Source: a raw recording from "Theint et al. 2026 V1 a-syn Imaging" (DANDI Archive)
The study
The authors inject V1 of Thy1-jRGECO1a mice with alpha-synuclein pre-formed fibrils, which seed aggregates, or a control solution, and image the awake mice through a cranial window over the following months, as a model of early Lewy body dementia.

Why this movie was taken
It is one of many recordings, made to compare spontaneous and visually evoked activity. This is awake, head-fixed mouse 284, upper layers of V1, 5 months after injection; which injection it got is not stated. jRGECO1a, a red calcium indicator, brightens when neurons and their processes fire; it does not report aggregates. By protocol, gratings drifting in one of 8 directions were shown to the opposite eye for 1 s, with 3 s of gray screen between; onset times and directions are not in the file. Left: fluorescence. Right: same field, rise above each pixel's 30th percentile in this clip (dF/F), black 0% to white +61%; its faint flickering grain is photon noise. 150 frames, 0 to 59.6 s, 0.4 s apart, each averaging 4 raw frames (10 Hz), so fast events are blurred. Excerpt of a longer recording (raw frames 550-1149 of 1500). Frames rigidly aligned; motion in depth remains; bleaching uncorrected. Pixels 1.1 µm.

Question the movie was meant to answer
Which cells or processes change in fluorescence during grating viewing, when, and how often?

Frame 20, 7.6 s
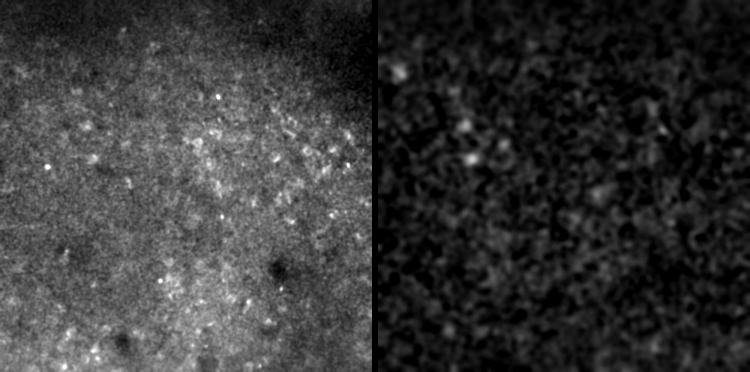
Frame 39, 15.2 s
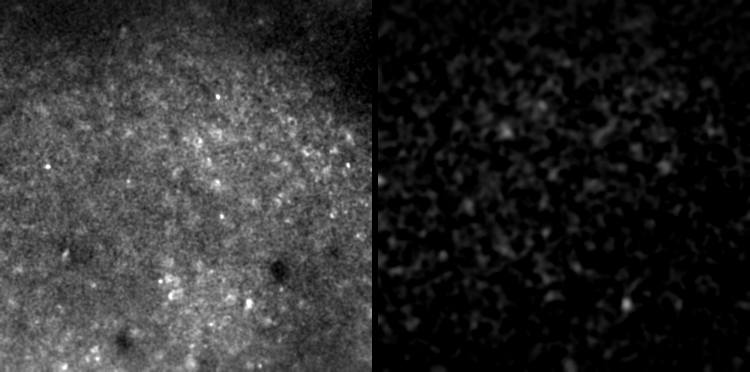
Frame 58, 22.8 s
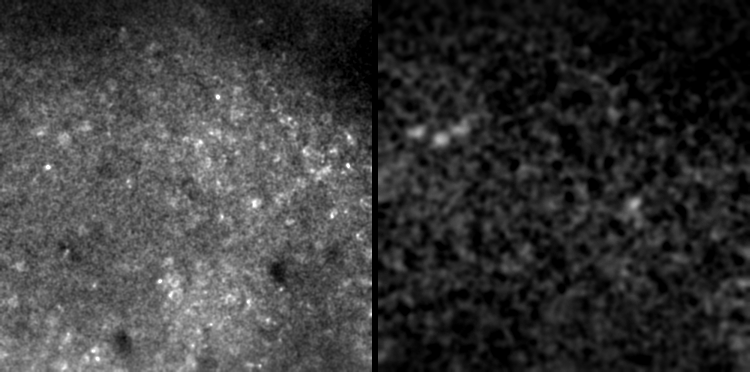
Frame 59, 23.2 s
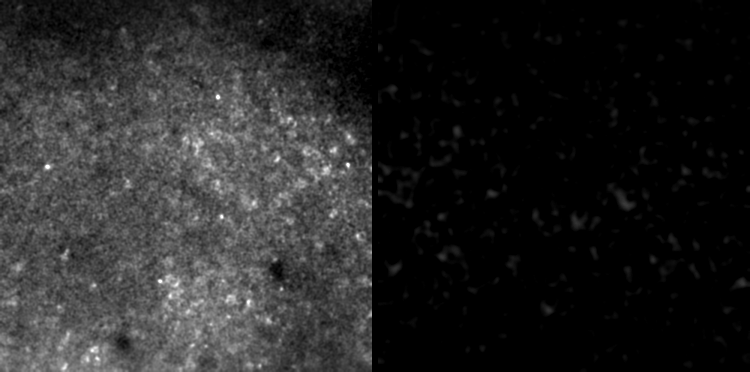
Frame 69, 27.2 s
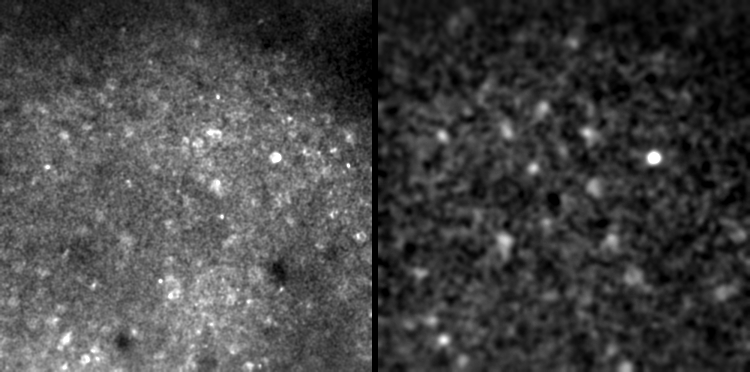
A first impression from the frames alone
The same multi-neuron ensemble reassembles in partial versions about 27 and 32 s apart, off the stimulus rhythm. Seen in frames: at 8.4 s and 35.6 s the close-ups show the same four sites lit together (a central soma and three lower-field cells), with the 0.0 s cell weak at 8.4 s and strong at 35.6 s. At 3.2 s the 0.0 s cell, two of those lower cells and a cell further right are lit, and all four sites are raised again at 35.6 s. The notes describe these as separate, mostly different groups. Inference: these are overlapping draws from one assembly. The three times fall at about 3.2, 0.4 and 3.6 s of the 4 s cycle, so a shared grating response is a poor explanation, and recurrent coupling or shared arousal input is better. Other work describes spontaneous ensemble recurrence in V1. Its stability months after injection could be a useful readout here.

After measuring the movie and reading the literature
Co-firing visual neurons follow the stimulus rhythm
A few mouse visual-cortex neurons light up together more than once, but five of the six named cells also follow the 4-second rhythm of the moving-stripe stimulus, so the repeats need no hidden cell assembly, though why the cells co-vary could not be tested.

What cannot be tested comes first: stimulus onsets, directions and behaviour are not in the file, and the source paper could not be opened.

The first reader saw real cells lighting together. The central soma and three lower cells reach 7 to 8 noise units at 8.4 s; all six named sites reach 5 to 7 at 35.6 s; four of six are lit at 3.2 s. Frames 22 and 90 share seven ROIs, the most of any frame pair, although a film-wide maximum of seven is not exceptional (p = 0.096).

'Off the stimulus rhythm' is not supported. Phases of 3.2, 0.4 and 3.6 s lie within 1.2 s on a circular cycle, not scattered. Three random times would do so 37% of the time, so the phases argue neither way. The better test is each cell's whole trace: five of six named sites lock to 4.0 s, and still do when the chosen moments are flattened (p 0.030 or less). In this film 47 of 150 ROIs lock, 272 of 710 over five grating films, and 9 of 150, chance level, in one black-screen film. That points to grating drive; cause remains inferred.

Some evidence runs the other way. The right-hand cell is not locked, nor are two of the seven ROIs shared by frames 22 and 90, one of which is lit at all three moments. Onset phases alone are significant in one of five core cells, and the six events with at least three core cells do not cluster significantly (p = 0.11).

Beyond the rhythm, the five core cells co-vary: residual pair correlation is 0.265. Outside the chosen moments it is 0.119 (p = 0.013), and 0.056 (p = 0.09) after local and global signals are regressed out, so this part is weak and may be field-wide. Trials with all four core cells are no more common than chance (2 of 14, p = 0.15). Film-wide, pairwise correlation exceeds phase-preserving shuffles in six of six films, including darkness. Shared tuning, arousal and coupling all predict that.

A month earlier, in darkness, three of the five sites co-fire once, if they are the same cells: a lead only.

Processing could not easily create the co-firing: alignment is within 0.3 pixel and transients last several frames. But averaging four raw frames can merge events up to 0.4 s apart into one, the excerpt holds only about 15 grating cycles, and depth motion is uncorrected.

The nearest opened paper, PMC8376248, already describes recurring, long-lasting V1 ensembles. Nothing here is established as new or bears on alpha-synuclein.

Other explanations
1. Internally generated assembly independent of the gratings (first reader): about 12%. For: residual correlation; co-activity in darkness; D1, D2, D3 tentatively together in darkness; unlocked cells E and (142,97) among the shared sites. Against: 5 of 6 sites locked; trials with C, D1, D2 and D3 all responding are no more than chance (2 of 14 versus 0.75, p = 0.15); residual weak after global regression.
2. Chance overlap of independently stimulus-locked cells: about 10%. For: 9-22 overlap p = 0.32; all-four trials p = 0.15; film maximum p = 0.096; residual outside chosen windows p = 0.09 after global regression. Against: count of overlapping frame pairs; cells per trial vary more than independent (2.5 versus 1.2, p = 0.004); frames with at least 3 of 5 cells, 8 versus 2.8 under whole-cycle shifts (p = 0.005).
3. Artefact of neuropil, depth motion or brightness: about 3%. For: brighter whole frame at 8.4 s with low match to the mean; global regression shrinks the residual. Against: multi-frame decays, tiny shifts, neuropil subtraction.
4. Fixed direction order repeating every 32 s: cannot tell. No clear lag-8 peak: -0.04 in the main film, neighbours -0.11 and -0.14.

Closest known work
Nearest: PMC8376248 (passages read): same - two-photon imaging of awake mouse V1 layer 2/3, ensembles in spontaneous and grating-evoked activity, circular-shift null, stability over weeks. Different - GCaMP6, no injection, one grating orientation, longer data. Left as new: nothing established; only the unverified D1-D2-D3 subset in a mouse of unknown injection.
PMC5955581 (passages read): same - awake V1 with gratings, shared trial-to-trial variability, high population activity during running. Different - 12 directions of 5 s, known onsets.
PMC13012721 (passages read): same - V1 noise correlations, higher between neurons of the same tuning class. Different - scale, known stimuli.
PMC8643497 (passages read): fibril-seeded mice, raised pair correlations during whisking, none while stationary. Different - somatosensory cortex, striatal injection.

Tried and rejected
Whole-population mean at 4 s: no peak in the main film. Closeness of the three phases as evidence for locking: rejected, p = 0.37. Onset phases: only D1 significant. Comparing 4.0 s with other periods: margins thin for C and D3, so replaced by segment-shuffled surrogates. Matching the field of rec_16235826: no match; rec_16235823: overlapping, moderate local matches of 0.30-0.52. Plain circular shifts: too lenient, replaced by margin- and phase-preserving shuffles. Lag-8 direction repeat: no clear peak. Not possible: all 1500 raw frames, onsets, directions, running, pupil.

